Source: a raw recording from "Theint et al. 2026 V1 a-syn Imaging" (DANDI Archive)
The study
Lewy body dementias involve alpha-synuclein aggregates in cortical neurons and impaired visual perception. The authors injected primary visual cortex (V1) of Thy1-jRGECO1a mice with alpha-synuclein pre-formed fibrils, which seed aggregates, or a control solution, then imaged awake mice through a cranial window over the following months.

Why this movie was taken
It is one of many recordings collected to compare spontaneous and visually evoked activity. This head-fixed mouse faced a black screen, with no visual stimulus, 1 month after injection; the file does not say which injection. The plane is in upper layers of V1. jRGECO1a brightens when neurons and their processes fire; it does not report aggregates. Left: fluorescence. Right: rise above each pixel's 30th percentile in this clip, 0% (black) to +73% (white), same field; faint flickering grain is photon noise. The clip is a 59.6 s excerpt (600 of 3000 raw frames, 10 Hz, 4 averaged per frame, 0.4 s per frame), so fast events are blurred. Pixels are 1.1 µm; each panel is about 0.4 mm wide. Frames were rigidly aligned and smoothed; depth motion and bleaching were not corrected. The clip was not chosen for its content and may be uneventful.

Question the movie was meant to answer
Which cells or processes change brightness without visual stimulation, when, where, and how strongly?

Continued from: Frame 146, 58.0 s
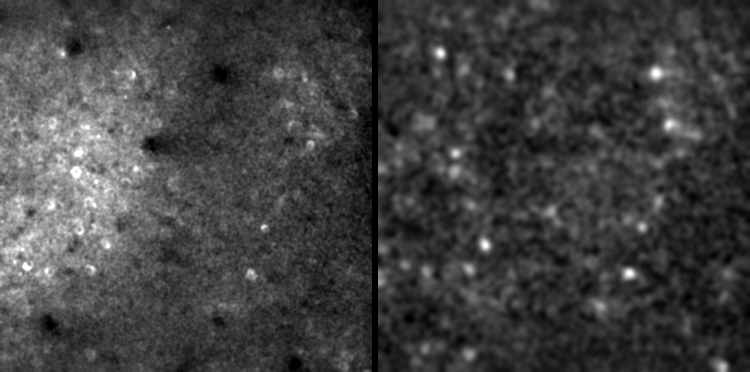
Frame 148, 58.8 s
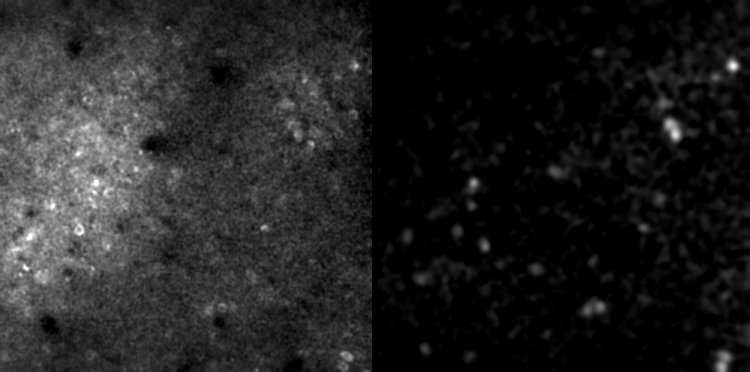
The large shared rise briefly persists, then collapses, leaving a few local neurons over nearly dark neuropil. At 58.4 s neuropil is still about 7–12% up, highest in the dimmer half, where two adjacent ring-shaped neurons now dominate at the top of the scale. One of them was active at 58.0 s. Both remain 50–60% up at 58.8 s, longer than the sensor's decay allows after one burst, so they probably kept firing, perhaps under shared local input. They lie in the cluster that fired at 20.0–20.4 s, and about two thirds of the cells active at 58.4 s had also fired then, so this local circuit appears to be recruited again by a strong shared rise. In the brighter half one neuron stays near 65% at 58.4 s before fading. A neuron near the dimmer half's edge builds from 25% to 60% between 58.0 and 58.8 s, probably adding spikes.

The neuropil falls to about 1–3% at 58.8 s. Reduced common drive is the main reading, since most of the fine structure is still in place; a small depth shift may exaggerate the drop. The lower dimmer-half cell fades in steps, from about 70% to 45% and then to baseline, as calcium clearance would predict.

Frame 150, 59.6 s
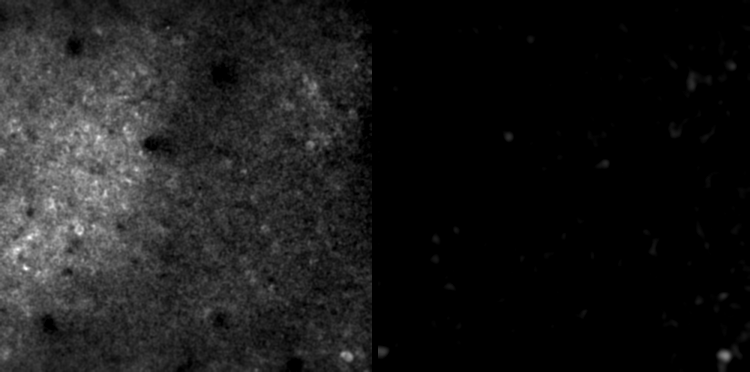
The network falls from a few local neurons to near-silence as the clip ends. At 59.2 s the neuropil is already dark, yet a neuron in the dimmer half's corner, building since 58.4 s, exceeds 70%, then falls to about half by 59.6 s. Its ring is recognisable throughout, so it probably fired its own short burst without broad drive. Another neuron in the dimmer half, closer to the field's centre, rises to about 40% only at 59.2 s and is almost gone one frame later, as a brief burst would be with this sensor.

The two adjacent neurons from 58.4 s fade one after the other, the lower first, and the edge neuron dims stepwise. This fits separate spiking followed by calcium clearance.

By 59.6 s raw fluorescence has sunk about 10% below its usual level in both halves, lower than in any other frame. The cells and vessels still match their normal pattern, with slightly lower contrast, so the plane has not moved far. The fall may combine the end of shared firing with a small depth shift or with more blood above the tissue absorbing light after the surge; nothing here separates these, so the final silence is probably exaggerated.

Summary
Excitatory neurons in upper V1 stay active in front of a black screen, driven by recurrent, thalamic and arousal-related input. Spikes admit calcium, which brightens jRGECO1a; in these mice the signal halves in about 110–180 ms (PMC6181368), so most single bursts fade within a frame and cells that stay bright longer are firing repeatedly. Sparse firing by changing sets of neurons alternates with brief rises shared by cells and neuropil. The largest is a surge from 19.6 to about 23 s: neuropil climbs to about 15% above baseline, a cluster in the dimmer half fires at 20.0–20.4 s, and neuropil peaks at 16–20% at 21.2 s. Other large rises come at 24.4 s (13%) and 58.0–58.4 s (15%), and weaker ones at 1.6, 5.2, 28.4 and 38.8 s (7–9%). The rise at 1.6 s spanned one side of both halves, and that at 11.6 s was mainly in the brighter half. Between them single neurons fired over quiet neuropil, for example one near the centre from 12.4 to 15.2 s, one at 22.0–23.6 s and a corner neuron at 59.2 s. Near-silence came around 4.4, 12.4, 37.6, 42.4, 46.0, 56.6 and 59.6 s.

The tissue clearly moved only from 20.8 to about 24.4 s, most at 23.6–24.0 s, and slightly at 58.0–59.6 s. Elsewhere its fine structure held steady, so most rises, lulls and changes of cell are activity. Movement coinciding with the largest surge suggests a body movement or arousal, but behaviour is not shown; in darkness, running modulates only a minority of V1 excitatory neurons (PMC5030095).

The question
The movie answers much of it. Scattered cell bodies in both halves change most, commonly by 40–60% and sometimes beyond 73%, where the scale ends; on average about eight are active per frame and up to 30 in the surge. Neuropil changes less, up to about 20%, but nearly in step across both halves, as expected for neuropil, which is coherent over at least 200 µm in V1 (PMC5519560). Processes are seldom clear (the beaded one at 5.2 s is the best). Firing is least certain at 20.8–24.4 s. The field-wide rises are credible: neuropil went both up and down while the plane was displaced, and another recording of this mouse shows rises of 10–20% with little or no displacement. Spike counts remain unresolved. With the injection unknown, nothing here bears on alpha-synuclein.

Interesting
1. Two strong surges recruit many of the same neurons: 17 of 30 cells active at 58.0–58.4 s were also active at 19.6–20.4 s, against about five by chance, while most other rises overlap little with the first. A preferred ensemble is plausible. Confidence is moderate, because the plane may have shifted slightly and similarly both times. Many more events, with a calcium-insensitive reference label and running and pupil records, would test it.

2. Neighbours tend to fire together. A pair 33 µm apart in the brighter half is co-active in eight frames against about one by chance, including both bursts at 29.6 and 31.2 s, and cells within 40 µm are more correlated than distant ones. Shared input or direct connections could explain it. Confidence is low to moderate, since pairs were picked after the fact and local haze can leak into cell signals. The whole recording with local neuropil correction, then holographic stimulation of one cell, would test it.

3. One ring-shaped neuron in the dimmer half stays bright in raw fluorescence between events yet also rises by about 40–50% at 5.2, 13.6, 25.6 and 28.4 s. It may express more sensor, hold high resting calcium or fire steadily; sensor stored in lysosomes, known in these lines (PMC6181368), could add brightness. I am fairly sure of the persistence, not the cause. Targeted electrical recording and a calcium-independent measure of sensor level would separate these.

